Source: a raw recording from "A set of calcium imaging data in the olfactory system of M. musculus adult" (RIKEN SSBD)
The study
In vivo two-photon GCaMP imaging at several levels of the adult mouse olfactory system, comparing activity during nasal airflow (natural breathing, artificial sniffing or continuous flow) and during odors.

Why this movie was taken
It is one trial of a series on mechanosensory (airflow) responses, and was not selected for what it shows. It films olfactory sensory neuron cell bodies in the olfactory epithelium of a living mouse; site and odor use are inferred from the folder name "OE_odor". GCaMP (variant not recorded) brightens when calcium rises. Artificial sniffing is inferred at one cycle per 0.6 s; an unnamed odor probably follows, with onset inferred at about 49 s, not recorded. Both panels show the same 509 x 24 µm strip, 0.66 µm per pixel. Top: gray fluorescence, lightly smoothed. Bottom: dF/F against the 42-47 s mean, blurred 3 µm: black no change, red to yellow to white increases, blue to cyan decreases. There are 282 frames, 0.106 s apart, each the mean of 3 scans, covering 30.0-59.8 s of a 60 s recording. No motion or bleaching correction; airflow may move the tissue.

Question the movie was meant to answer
Does calcium in these sensory neurons change with artificial sniffing or around the presumed odor period, and if so, when and in which cells?

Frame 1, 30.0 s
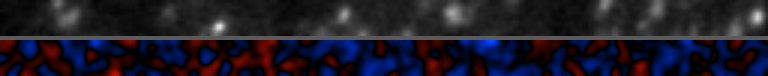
The olfactory epithelium here is a sheet of sensory neurons, each normally expressing one odorant receptor type and sending a dendrite to cilia in the nasal mucus and an axon to the olfactory bulb. From other work, odorant binding activates Golf and adenylyl cyclase III, and cAMP opens CNG channels that admit calcium. A calcium-activated chloride current adds to the depolarization, and firing then brings calcium into the soma through voltage-gated channels, where GCaMP would report it. Some of these neurons also respond to mechanical pressure through the same cAMP cascade, so airflow alone might excite them. The trial can test whether presumed sniffing at 0.6 s per cycle drives somatic calcium, and whether a probable odor near 49 s recruits particular cells.

At 30.0 s the neurons appear to be near their later reference level. A handful of compact, soma-sized spots stand out from a dim background, but their brightness may reflect GCaMP expression or focal depth as much as resting calcium. Weak increases and decreases are interspersed along the strip without clearly following these cells, which suggests noise or slight tissue movement more than coordinated activity. If sniffing is already under way, one frame cannot show whether calcium follows it.

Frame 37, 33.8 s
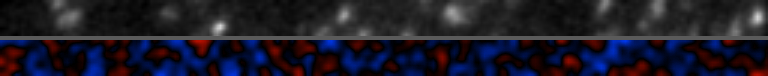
The sensory neurons hold a steady somatic calcium level over these 3.8 s: the same bright cell bodies keep their places and nearly the same GCaMP brightness. Most weak rises and falls swap location from moment to moment without staying on any soma, which supports the earlier reading of noise.

Under this flicker runs a regular beat. The tissue slides along the strip by about 0.1 µm to either side every 0.6 s, and strip-wide fluorescence rises and falls by about 0.6% with the same period, so the presumed artificial sniffing is very probably running. The beat includes the dim tissue between cells, so small tissue or focus movement explains it more simply than firing. Calcium cannot be excluded, because GCaMP and somatic clearance usually decay over several hundred milliseconds or more and would blur input every 0.6 s into just such a small ripple.

If sniffing runs both now and during the 42-47 s reference, a sustained elevation would cancel out of dF/F. What can be excluded is a large, lasting change in individual cells. Many neurons may simply be insensitive to this airflow or firing too sparsely to detect.

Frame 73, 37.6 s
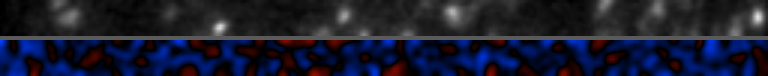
The sensory neurons still show no cell-sized calcium response. The same somata keep their positions and nearly the same GCaMP brightness through 37.6 s, and no rise stays on one cell from one moment to the next.

Decreases outnumber increases at several moments, such as 35.7 and 37.6 s, but averaged over each second the strip sits only about 1% below its reference level, as it did earlier. The dip therefore does not mark a new change. It spans somata and the dim tissue between them, so it does not look like particular neurons falling silent; slightly brighter tissue or a small focus difference in the 42-47 s window would explain it.

The 0.6 s beat continues, with a tissue shift of about 0.1 µm and a strip-wide brightness ripple under 1%. Because dim tissue joins in, this probably reports sniff-driven movement more than firing, although a small calcium component stays possible. A large, sustained change in single cells remains unsupported before the probable odor.

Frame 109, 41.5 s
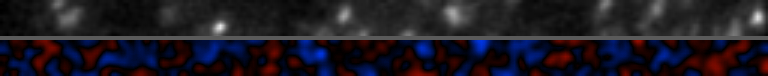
The sensory neurons remain at a steady somatic calcium level as the trial reaches the edge of the reference window. The same cell bodies keep their positions and nearly the same GCaMP brightness, and none holds a rise from one moment to the next. The most variable patch lies in dim tissue beside a pair of brighter somata; it changes shape and sign each time, as expected where low baseline fluorescence inflates dF/F noise.

The weak bias toward decreases eases, from about 1% below reference at 38 s to about 0.7% by 40-41 s. Because this drift again crosses somata and the dim tissue between them, a small focus or background change explains it better than recruitment of neurons. Bleaching alone would have left earlier moments brighter, not dimmer.

The 0.6 s beat keeps its small size in both tissue position and overall brightness. Any airflow-driven calcium is therefore either a ripple no larger than this movement-like beat or a plateau shared with the reference. The probable odor, still several seconds away, should be a better test of these cells.

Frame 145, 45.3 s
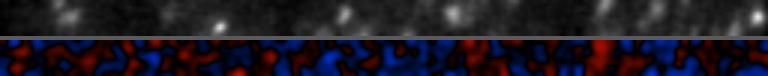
The sensory neurons stay at a steady calcium level through the first part of the 42-47 s reference window: the same somata keep their positions and nearly the same GCaMP brightness. dF/F must average zero over this window, so a constant airflow-driven plateau would be invisible here, but a brief large transient in a single cell should still stand out, and none does.

Rises are somewhat more widespread at 42.1 and 44.6 s, across somata and dim tissue alike, and fade by the next moment compared. Two small rhythms run through the strip: the regular 0.6 s beat, which moves the tissue slightly, and a slower one near 0.85 s that is probably the animal's own breathing; anesthetized mice in similar imaging breathed at 0.5-1.5 Hz (PMC7335155). Moments about one sniff apart should look alike if only the sniff acted, so the abrupt switches probably come from this slower rhythm and noise.

At 45.3 s a weak rise overlaps one elongated cell profile. The cell is not clearly brighter, so this is at most a candidate for spontaneous firing and needs to persist to count.

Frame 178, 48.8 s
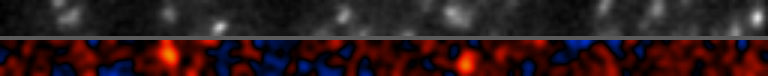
Two sensory neurons have probably just begun a calcium rise, the first cell-sized change to stand clear of the earlier flicker. One is a dim soma that GCaMP now shows more brightly; the other lies against a brighter soma, where the adjoining dim area fills in. Both were near reference at 48.2 s, so the rise developed within about 0.6 s, while the brightest somata barely changed. This selectivity, without matching shifts of other cells, argues against tissue movement.

The timing fits the probable odor, whose onset near 49 s is itself only inferred. If so, these cells' receptors probably bind it, and CNG-driven depolarization and firing are bringing calcium into the soma. A pressure change at odor delivery or spontaneous firing remains possible, and persistence is still to be shown.

Weak rises also spread across somata and dim tissue, perhaps from out-of-focus responding cells or a small background change. The elongated cell's candidate rise at 45.3 s did not persist, so it does not count.

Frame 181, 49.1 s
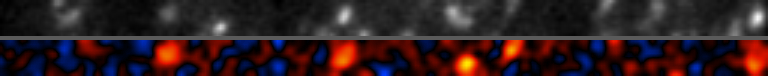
The sensory neurons are now responding as a selective group. The two early rises persist, confirming them as calcium responses: the dim soma holds roughly level while the cell against the brighter soma keeps climbing. Three more join in sequence. A dim, elongated cell near the second responder and a bright soma at one end of the strip rise by 48.9 s, and a mid-strip soma by 49.0 s, with GCaMP visibly brighter there by 49.1 s. Another compact bright soma and the pair at the opposite end stay near reference, so neither brightness nor a shared shift explains who responds.

This fits an odor binding only some receptor types. The stagger of a few hundred milliseconds probably reflects differences in odor arrival, receptor sensitivity and time to firing threshold. A pressure step at delivery could also recruit a subset.

The widespread weak rise at 48.8 s has faded, so it was probably background fluctuation, not out-of-focus responders.

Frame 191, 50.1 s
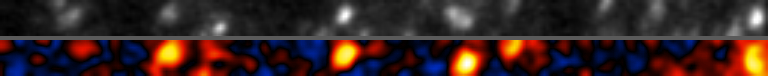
The same five sensory neurons deepen their calcium response, and all are still gaining at 50.1 s. The cell against the brighter soma climbs fastest, reaching about half its rise by 49.3 s and then slowing. The mid-strip soma and bright end soma climb more gradually, and the early dim soma, among the first to start, is one of the slowest to build. The dim, elongated cell rises fast but stays at a lower level.

A sustained climb suggests continued receptor drive and firing, with calcium entry still exceeding clearance, although slow GCaMP kinetics would also smooth the rise. No shared dip recurs at the presumed 0.6 s sniff, so any sniff-locked modulation is small beside the rise. The stable set of strong responders fits odor selectivity, but a sustained pressure change at delivery remains possible.

Between the early dim soma and the neighbouring compact bright soma, the weak rise gathers at two small foci, probably out-of-focus neurons or processes that also respond. Another weak rise flanks the pair at the opposite end. The compact soma itself does not clearly respond.

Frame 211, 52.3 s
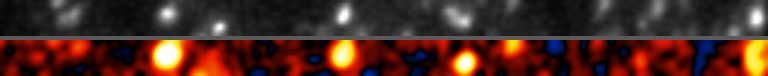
The responding sensory neurons reach their highest calcium about 3 s after the first rises, each on its own schedule. The cell against the brighter soma and the elongated cell top out near 51.3-51.5 s and then slip slightly. The mid-strip soma and bright end soma crest near 51.8 s. The early dim soma is still gaining, passing the ceiling of the dF/F display; its high at 52.3 s stands on that broad rise and coincides with a brief strip-wide brightening, so it is partly shared flicker.

These separate time courses suggest cell-specific drive and firing, perhaps from different receptor affinities, more than one shared pressure signal. Calmodulin-dependent feedback adapts the CNG channels when cAMP stays high (PMC7198493), which could contribute to the first slips.

Weaker cells now join. The compact bright soma and a dim profile between the elongated cell and the bright end soma rise gradually from about 51 s, to roughly 15% above reference. Slow drift in depth is less likely, because neighbouring somata stay level. The two foci beside the compact soma and the patch flanking the opposite pair peak near 51.5 s. The strong responders share no obvious sniff-paced ripple.

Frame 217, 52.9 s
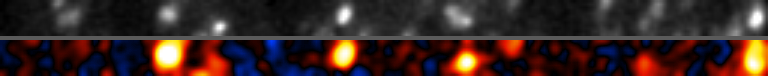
Four strong responders keep their somatic calcium high through the next 0.6 s, roughly one presumed sniff, while the weaker elongated cell ends lower. The early dim soma drops back from its 52.3 s high by 52.4 s but stays at least as bright as just before it, so the high was a brief excursion on a broad plateau. The cell against the brighter soma weakens slightly, while the mid-strip and bright end somata roughly hold. With these different courses in different cells, neither a common sniff-paced dip nor a uniform loss of drive is evident.

Receptor drive and firing probably still offset calcium clearance in most cells. The slow slip of the elongated cell and of the cell against the brighter soma, which began about a second earlier, could be early CNG-channel desensitization.

The weak responders persist. The compact bright soma stays about 15% and the dim profile near the bright end soma about 19% above reference, well clear of their earlier flicker. The foci beside the compact soma and the patch flanking the opposite pair remain elevated but are past their peak.

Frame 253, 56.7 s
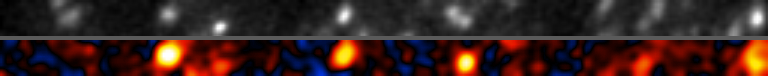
The responding sensory neurons are losing somatic calcium, though all four strong responders remain well above reference at 56.7 s. The elongated cell and the cell against the brighter soma fall steadily; the latter loses about a third of its rise. The early dim soma stays high to about 54.8 s, then dims by a similar fraction. The mid-strip and bright end somata lose only about a seventh. The elongated cell is weak but still about 18% above reference at 55-56 s.

Non-responding somata keep their brightness, so bleaching or a shared focus shift explains this poorly. Calcium clearance now probably exceeds entry, through CNG-channel desensitization, reduced firing or odor leaving the mucus; odor offset is unknown. The gradual fall over seconds suggests that some drive continues, although slow GCaMP decay contributes.

Two weak responders behave differently: the compact bright soma and the dim profile near the bright end soma hold a steady rise of about 18% and do not decline. The foci beside the compact soma and the patch flanking the opposite pair fade, so they are probably separate cells or processes.

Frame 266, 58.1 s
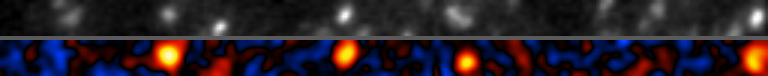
The four strong responders keep their somatic calcium well above reference about 9 s after the first rises, and all four continue their slow decline. The cell against the brighter soma weakens most, while the early dim soma ends lower after rallying at 57.7 s. That rally coincides with a weak rise across dim tissue, reversed by 57.9 s, so it is probably shared background flicker. The mid-strip and bright end somata each lose only about a tenth of their remaining rise. The elongated cell is now close to its earlier flicker.

Calcium this persistent suggests that some receptor drive and firing continue, or that the odor clears slowly from the mucus; GCaMP decay alone would probably have brought a larger fall. Cell-to-cell differences could reflect receptor affinity or adaptation.

The dim profile near the bright end soma flickers but averages about 17% above reference, unchanged over several seconds. The compact bright soma also holds, at about 19%, with its outline and position nearly constant. Both look like real weak responders that are not yet recovering, although a slow change in depth cannot be fully excluded.

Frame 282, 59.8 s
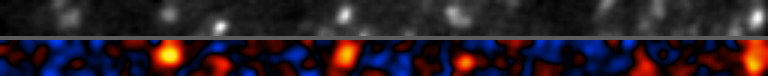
The strong responders end the trial with calcium still raised but unequally spent. The cell against the brighter soma keeps about a third of its peak rise, while the early dim soma, mid-strip soma and bright end soma keep roughly half; the elongated cell keeps only about a fifth. Over these last 1.7 s the mid-strip and bright end somata nearly hold, and the early dim soma and the cell against the brighter soma slip a little further. The high at 58.4 s and the drop by 58.6 s occur in both of these cells and across dim tissue, so that step is shared flicker on a slow decline. Drive is probably fading cell by cell, perhaps through stronger adaptation or a higher odor threshold in the faster-fading neurons.

The compact bright soma and the dim profile near the bright end soma hold their weak rises, about 20% and 17%, without decline.

Eleven seconds after onset, calcium has not recovered. Overall, the trial shows a selective, sustained response near the presumed odor onset. The only sniff-paced signal is a small beat shared with dim tissue, probably movement; without recorded timing, odor and pressure remain inseparable.

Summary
Olfactory sensory neurons turn receptor activation in their cilia into cAMP, depolarization and firing. In other work, voltage-gated calcium entry then fills the soma, where GCaMP reports it. From 30.0 to 48.2 s, the somata held steady calcium apart from unsustained flicker and a small strip-wide beat every 0.6 s. Two cells rose by 48.8 s and three more by 49.1 s, while other somata stayed near reference. Four cells became strong responders, and the elongated fifth stayed weaker. They peaked between about 51.3 and 52.6 s, the early dim soma last, then declined slowly. By 59.8 s the cell against the brighter soma kept about a third of its peak rise and the elongated cell about a fifth; the other three kept roughly half. A compact bright soma and a dim profile near one end rose later, from about 51 s, to 15-20%, and did not decline. Small foci beside the compact soma and a patch flanking the opposite pair rose weakly, peaked near 51.5 s and faded. Receptor-specific drive probably selected these neurons, with clearance and adaptation shaping the decline.

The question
The movie answers this partly. Somatic calcium rises clearly around the presumed odor period in five cells: the early dim soma, the mid-strip soma, the cell against the brighter soma, the elongated cell and the bright end soma. The compact soma and the dim profile are probable weak, delayed responders. The 30.0 and 41.5 s frames show no cell-sized response; 49.1 s shows all five responding, 52.9 s the strong phase, and 59.8 s incomplete recovery. Two other trials of the same strip recruit the same five cells at the same time. A sniff-paced signal is present throughout: the tissue shifts about 0.1 µm to either side every 0.6 s and overall brightness ripples by under 1%, up to about 4% in some cells. Dim tissue joins in, the mid-strip soma beats in opposite phase and the bright end soma not at all, so movement probably explains most of it; a small calcium ripple, or a plateau cancelled by the 42-47 s reference, is not excluded. The shift keeps much the same size across the onset, giving no sign of a large airflow change, but without recorded timing odor cannot be separated from a pressure change at delivery.

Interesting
1. The five clear responders start within about 0.3 s of one another but take different times to build, from half-rise near 49.2 s in the elongated cell and the cell against the brighter soma to about 50.1 s in the early dim soma. These two fast cells also lose the most calcium. The other two trials show nearly the same schedule, so I am confident that the kinetics belong to the cells; other work also finds diverse waveforms that are stable across trials (PMC7335155). Receptor affinity, adaptation or local odor access could cause them. Several concentrations, with odor-free pressure steps, would test it.

2. Three strong responders keep roughly half their peak about 11 s after onset, and two weak ones have not declined at all. Continued odor, slow clearance from mucus or incomplete adaptation could sustain them. I am confident of the persistence in the strong cells, but not the mechanism. Longer recordings with measured odor offset, and blocking adenylyl cyclase III or CNG channels, would separate ongoing transduction from slow calcium or GCaMP decay.

3. Five of the relatively few visible somata respond clearly, with two or more others responding weakly, which seems many if receptor tuning is narrow. A high concentration, a broadly activating odor or mechanosensitivity could explain this. Confidence is low because neurons with little GCaMP may be uncounted. Testing concentration series and odor-free airflow on the same cells, then identifying their receptors, would help.

